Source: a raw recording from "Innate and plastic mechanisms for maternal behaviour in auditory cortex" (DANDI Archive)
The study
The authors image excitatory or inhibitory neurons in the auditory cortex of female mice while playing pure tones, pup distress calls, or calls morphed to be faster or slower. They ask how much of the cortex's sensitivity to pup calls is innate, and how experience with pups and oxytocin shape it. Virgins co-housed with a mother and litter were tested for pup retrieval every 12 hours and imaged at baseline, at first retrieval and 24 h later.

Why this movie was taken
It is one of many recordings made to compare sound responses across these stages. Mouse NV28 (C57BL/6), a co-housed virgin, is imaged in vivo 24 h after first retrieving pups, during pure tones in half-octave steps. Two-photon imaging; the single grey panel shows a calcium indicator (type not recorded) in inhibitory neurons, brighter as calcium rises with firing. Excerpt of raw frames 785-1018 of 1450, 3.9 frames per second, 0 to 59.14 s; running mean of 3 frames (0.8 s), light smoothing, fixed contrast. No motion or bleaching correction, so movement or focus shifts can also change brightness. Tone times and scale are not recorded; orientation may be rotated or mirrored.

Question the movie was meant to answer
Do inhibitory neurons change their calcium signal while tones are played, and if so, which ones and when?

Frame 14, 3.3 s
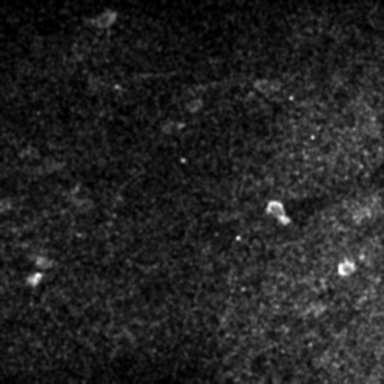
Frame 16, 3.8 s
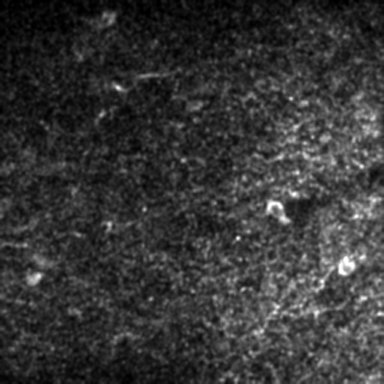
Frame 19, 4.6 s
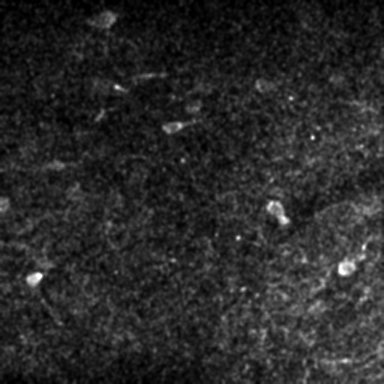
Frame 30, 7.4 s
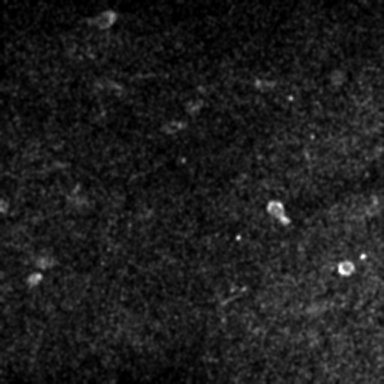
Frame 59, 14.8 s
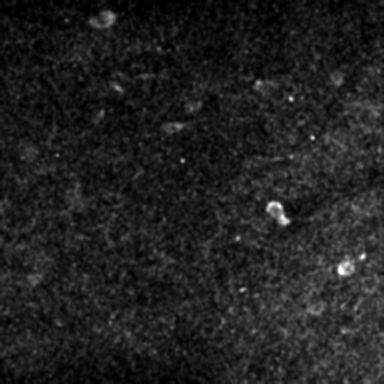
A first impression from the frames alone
Neuropil calcium follows a beat of about 5.1 s, but the surge size varies from a doubling to nothing. Seen: strong surges peak near 4.0, 24.6, 39.9, 45.1 and 50.2 s. Smaller ones come near 14.2, 19.7 and 29.7 s, with barely any at 9.2 and 55.6 s and none visible near 35 s. All fall close to one beat. Inference: a fixed sound schedule sets the timing. The size could reflect which tone was played, so that the pooled dendrites and axons are frequency-tuned even though most somata show no clear response. A soma-only analysis would miss this signal. It would also add neuropil contamination locked to the beat to every weak cell.

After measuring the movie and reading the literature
Inhibitory neuropil responds differently along a repeating nine-sound list
The fine mesh of inhibitory nerve branches in mouse auditory cortex brightens every 5.12 seconds, and by an amount that follows a repeating list of nine, probably nine tone pitches, while the cell bodies I picked mostly did not follow that pattern.

The test this claim most needs, sorting surges by tone frequency, cannot be run because sound times and order are not stored. What follows tests repeatability instead.

Inhibitory neurons fill auditory cortex with fine branches. Here that mesh brightens on a strict schedule: 10 of 11 trials show a peak on the beat, every 20 frames or 5.12 s, from barely visible to about +90% on the right of the field; one trial, near 35 s, shows nothing. Off-beat peaks also occur and are unexplained. Lateral shifts are small and unsystematic, and filaments and puncta brighten. Axial motion cannot be excluded directly. A light-leak control worked in two movies but failed in the main one.

All four pure-tone movies, from three mice, share the beat at the same raw-frame phase; neither call movie does, though one has a weak later component. Numbering trials by raw frame shows that size repeats along a list of nine: agreement 0.79, no permutation of 2000 as high, with other lengths weaker except the multiple 18. It survives removing near-silent items, though weaker: 0.48, cross-mouse p=0.033. Five of six movie pairs agree at p<0.05 uncorrected; NV25 with NV106 does not, p=0.088. Repeats also vary: one NV25 item fell from 0.69 to 0.45, and three repeated items in the second NV28 movie all grew. Averaging and excerpting cannot create this order but leave few repeats.

So the first reader's timing is right, and item-dependent size is supported. That items are frequencies, rather than levels or list positions, is inferred.

The soma comparison is narrower. Using profiles from other movies, 155 of 180 soma-sized neuropil patches matched, against 5 of 23 hand-picked somata before local subtraction and 1 of 23 after. This supports contamination in some cells, and agrees with the idea that a soma-only analysis would miss most of the signal. It does not show that somata are unresponsive: they may prefer other items, and full subtraction over-corrects.

The nearest paper opened, PMC5519560, already shows neuropil in visual cortex to be more reliable than somata; PMC7269667 shows that neuropil can change apparent frequency preference in auditory cortex. What remains is the inhibitory-labelled, auditory case, in three mice. The source paper could not be read, and the literature search was short. This is a solid, mostly expected result; its practical use is recovering a stimulus schedule missing from the archive.

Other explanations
1. Motion or focus change locked to sound, 4%. FOR: similarity to the median image dips at surges, as bright neuropil would also cause. Axial motion cannot be measured in one plane. AGAINST: no systematic lateral jump; a background-independent contrast measure on 4 landmarks shows no surge dependence like the neuropil (r=-0.01, 0.18, -0.44, -0.32). The negative values for both ring somata are a small warning of possible focus change or swamping.
2. Light leak or electronic pick-up, 1%. In the second NV28 movie a dark shadow changes by 6 while its surround changes by 82 units; in NV25 6 against 17. In the main movie the dark patch, at the top edge of the field, changed as much as its surround (52 versus 53), so the test failed there and goes against my reading for that spot. My first vessel box was uninformative.
3. Arousal or random gain as main cause, 3%. Gain variation exists, but permutation tests reject it as the whole.
4. Level, position or adaptation instead of frequency, about 12%. Not excluded.
5. Out-of-focus somata contribute; not separable here, although filaments and puncta resolve.

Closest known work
- Nearest: PMC5519560 (opened, passages). V1 neuropil is strongly stimulus-driven and more reliable than neighbouring somata. Same contrast as here. Differs: vision, mixed-cell neuropil, interneurons excluded. Left as new: the same contrast with an inhibitory-cell label in auditory cortex, one dataset, 3 mice.
- PMC7269667 (opened, passages): neuropil contamination can change best frequency in auditory cortex and create apparent tonotopic order. Same contamination warning; no inhibitory-only labelling in the passages read.
- PMC7331716 (opened, passages): routine neuropil subtraction, factor 0.9, in auditory cortex.
- PMC4460767 (opened): VIP cells by patch with tones; no neuropil shown.
- PMC5614559, PMC9249896 (opened): no match for 'neuropil'.
- PMC8387235 (opened, passage): pup retrieval; tones only to locate auditory cortex.

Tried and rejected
- List lengths 5-20: 9 and its multiple 18 stand out.
- Null items alone driving the result: rejected, but agreement weakens without them.
- First vessel box and main-movie dark patch: not usable as light-leak controls.
- Automatic soma picks mixed in neurites and puncta; replaced by 23 hand-picked somata.
- Full-weight annulus subtraction over-corrects: some somata become strongly anti-correlated (to r=-0.77).
- Off-beat peaks about 12 frames after some tones (raw 952, 992, 1012, 1072): unexplained.
- Call movies versus tone template: best of 20 offsets 0.60 and 0.52, not interpreted.
- Processing: running means of 3 frames (7 in NV106), smoothing and fixed contrast cannot create a 20-frame phase shared by separate files or a nine-item order. They blur onset by about 1 frame (3 in NV106). Excerpts cover 11-12 of 72 trials (11 of 45 in NV106), so each item has 1-3 repeats per movie. No projection was used.

